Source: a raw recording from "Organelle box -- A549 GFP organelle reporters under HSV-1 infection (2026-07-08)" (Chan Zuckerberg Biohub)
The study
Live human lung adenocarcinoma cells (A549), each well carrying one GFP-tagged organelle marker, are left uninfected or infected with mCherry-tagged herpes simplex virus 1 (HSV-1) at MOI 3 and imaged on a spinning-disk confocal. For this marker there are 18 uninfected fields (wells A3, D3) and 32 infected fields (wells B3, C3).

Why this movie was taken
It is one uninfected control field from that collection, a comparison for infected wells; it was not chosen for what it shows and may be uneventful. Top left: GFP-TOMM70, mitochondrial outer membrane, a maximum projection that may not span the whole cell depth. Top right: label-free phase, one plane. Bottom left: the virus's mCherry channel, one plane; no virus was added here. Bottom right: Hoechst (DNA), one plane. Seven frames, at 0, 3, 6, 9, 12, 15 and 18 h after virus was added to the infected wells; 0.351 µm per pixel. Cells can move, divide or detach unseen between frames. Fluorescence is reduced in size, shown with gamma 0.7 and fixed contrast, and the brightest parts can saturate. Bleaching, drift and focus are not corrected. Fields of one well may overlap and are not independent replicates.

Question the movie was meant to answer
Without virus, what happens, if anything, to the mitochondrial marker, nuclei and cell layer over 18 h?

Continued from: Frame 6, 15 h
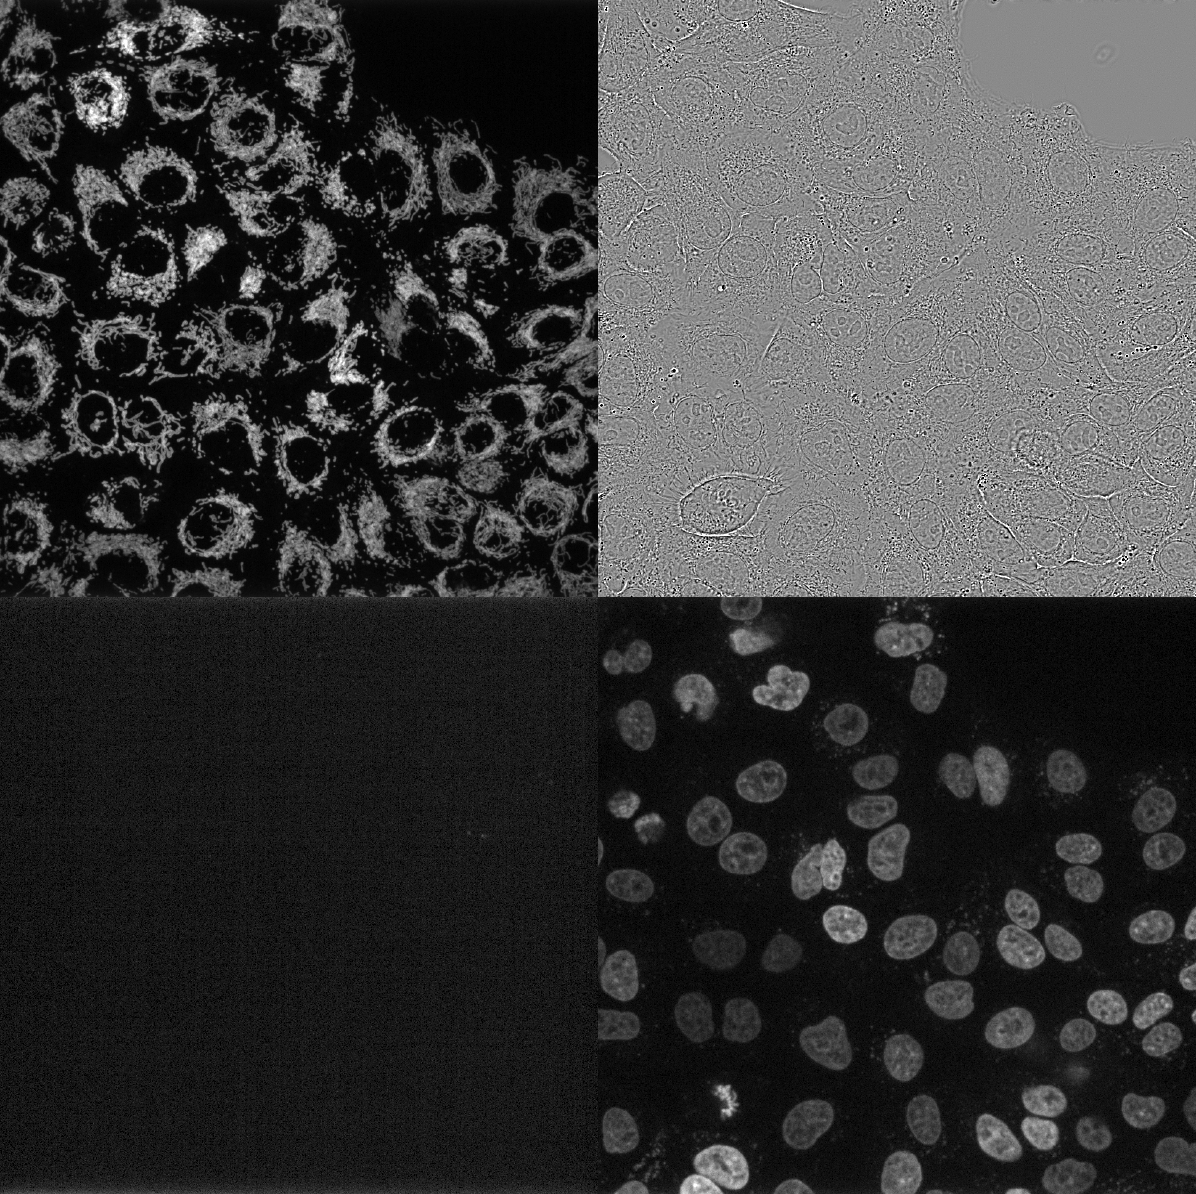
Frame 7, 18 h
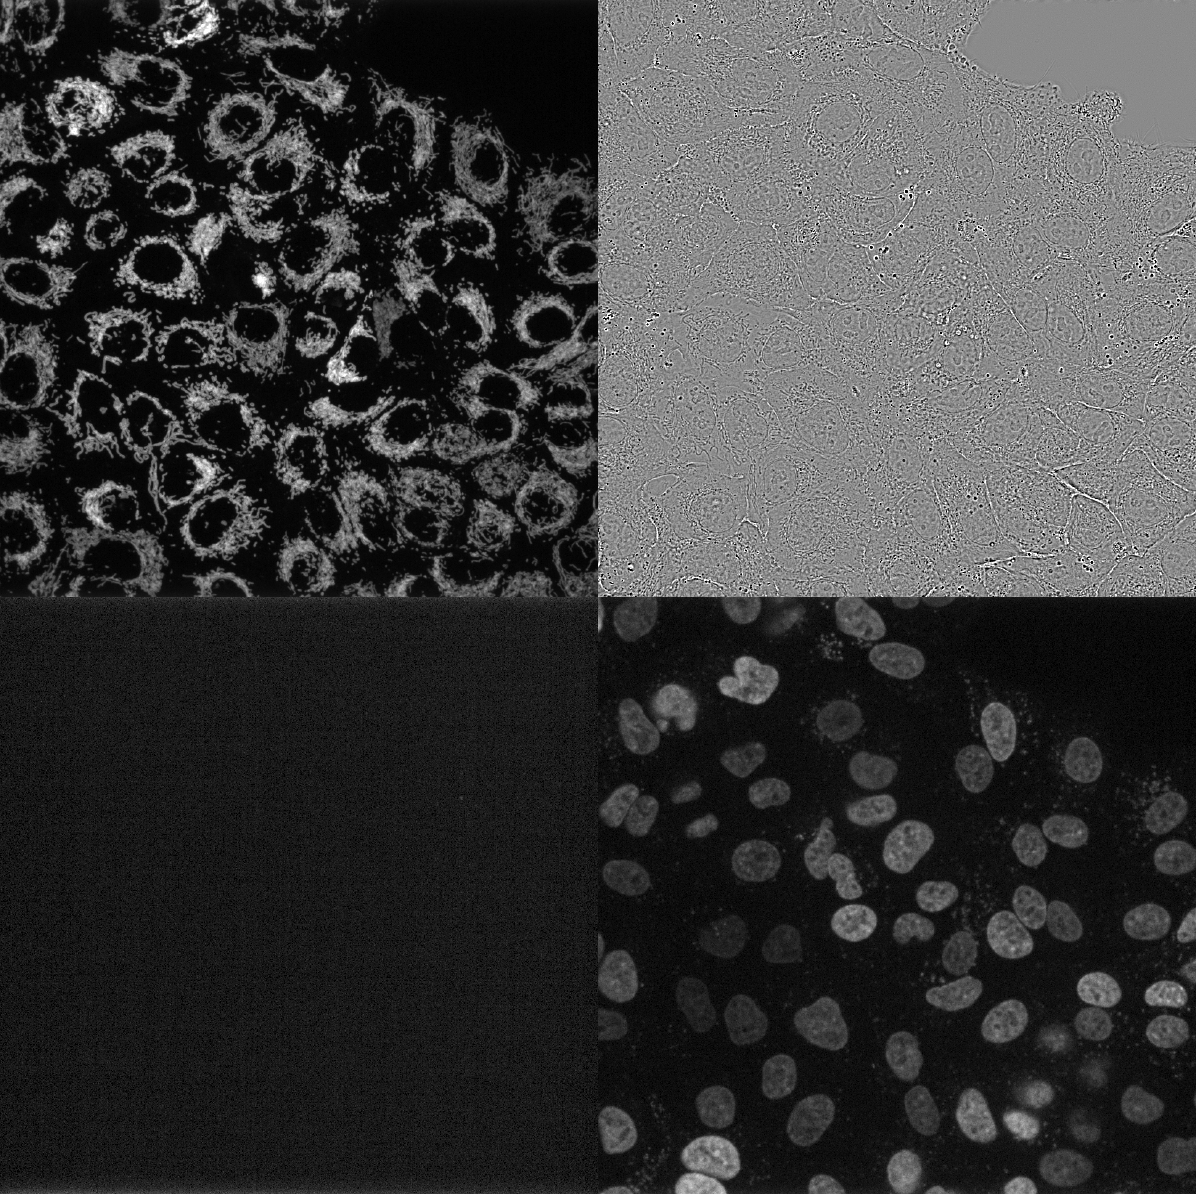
The metaphase cell below the flat group has completed division, and the sheet keeps proliferating to the end. In place of its chromosome bar are two intact nuclei in respread daughters, each with its own mitochondria, still mostly dense crescents of short elements. Long tubules do run between these daughters, but they lie in a narrow process that seems to reach down from one of the flat descendants, so they do not show how fast the new daughters rebuild a network. The small, bright daughters at the left now have larger, smoother nuclei, grown from about 90 to 120–140 µm² in section, as expected when chromatin decondenses. Near them, two large nuclei have given way to two smaller pairs, one still very small with compact mitochondrial clumps or rings, so probably just born. A third pair mid-sheet also looks new.

The four flat descendants keep dim nuclei and extended tubules. Several nuclei in the dense lower right are now blurred, probably lifted out of the single plane by crowding. A granular bulge at the outer edge shows no clear nucleus; it could be blebbing or a rounded fragment.

No mCherry signal appears. Over 18 h, uninfected cells remodel their mitochondria substantially through division and spreading, without a uniform, field-wide change.

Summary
Uninfected A549 cells grow and migrate as an epithelial sheet, and their mitochondria reorganise with each cell's state. At 0 h the sheet was patchy, with crescents, rings and, in one flat pair of cells, long branched tubules. Cells moved into the internal gap, which was nearly sealed at 9 h and closed by 15 h; the outer edge mostly advanced, with brief local retractions. Bare substrate fell from about 21% to 6% of the field.

Divisions continued throughout. I count roughly 55 nuclei at 0 h and 75 at 18 h, though migration through the field also contributes. A cell at the left rounded at 3 h and was two daughters by 6 h; another had condensed chromosomes at 9 h. The flat pair kept its tubules until 9 h; one cell was in anaphase with short mitochondria at 12 h, and four descendants with partly tubular networks were present at 15 h. A metaphase cell below them at 15 h had become two daughters, still with mostly short, clustered mitochondria, by 18 h. Drp1-driven fission followed by renewed fusion, as described for other dividing cells (PMC8595210), would explain this cycle, but neither was measured.

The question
Partly answered. Without virus, the layer becomes denser and closes its gap (0, 6, 9, 15 h), many nuclei divide, and mitochondria shorten in mitosis and lengthen afterwards, seen clearly only in the flat pair (9, 12, 15 h). No sustained collapse or fragmentation of mitochondria spreads across the field. Mitochondria enclose nuclei more completely with time: near-closed rings rise from about a third to 60% of nuclei and clear crescents become scarce, perhaps as cells spread. Two other uninfected fields show no such steady rise, so this is not a general control trend. GFP per labelled area and nuclear Hoechst both dim, here and in those fields, while GFP-labelled area grows; bleaching, dye dilution or focus could cause this, so it does not establish marker loss. mCherry stays at the level of other uninfected fields, and no death is certain. One field at 3 h intervals cannot give rates or show what infection adds.

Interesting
1. The flat pair has unusually dim nuclei, about 40% of the typical Hoechst intensity at 0 h, divides within the same 9–15 h window, and leaves four dim-nucleated descendants. A clonal, heritable state is plausible: thin, spread nuclei, or Hoechst efflux, since a side population of A549 cells (about 6%) excludes Hoechst and expresses high ABCG2 (PMC6000669). Dimness is clear, cause unknown. Lineage tracking, z-stacks and an ABCG2 inhibitor would test it.

2. Small Hoechst-positive specks lie outside nuclei in every frame, conspicuously in edge cells, and become several-fold more numerous by 18 h. They also increase in uninfected fields of this well and another, and none appear on bare substrate. They overlap GFP-TOMM70 barely more than chance, which does not decide between dye in lysosomes, mitochondrial nucleoids, DNA debris or mycoplasma. Their presence is sure, their identity is not. LysoTracker, anti-DNA staining and mycoplasma PCR would separate these.

3. Near the upper left, what is probably one cell keeps bright, dense mitochondria, with irregular or fragmented DNA beside it early and a lobed nucleus at 18 h. It may have survived a faulty mitosis; identity across gaps is moderately sure. Frequent H2B and lamin imaging, with DNA-content measurement, would show its origin and ploidy.

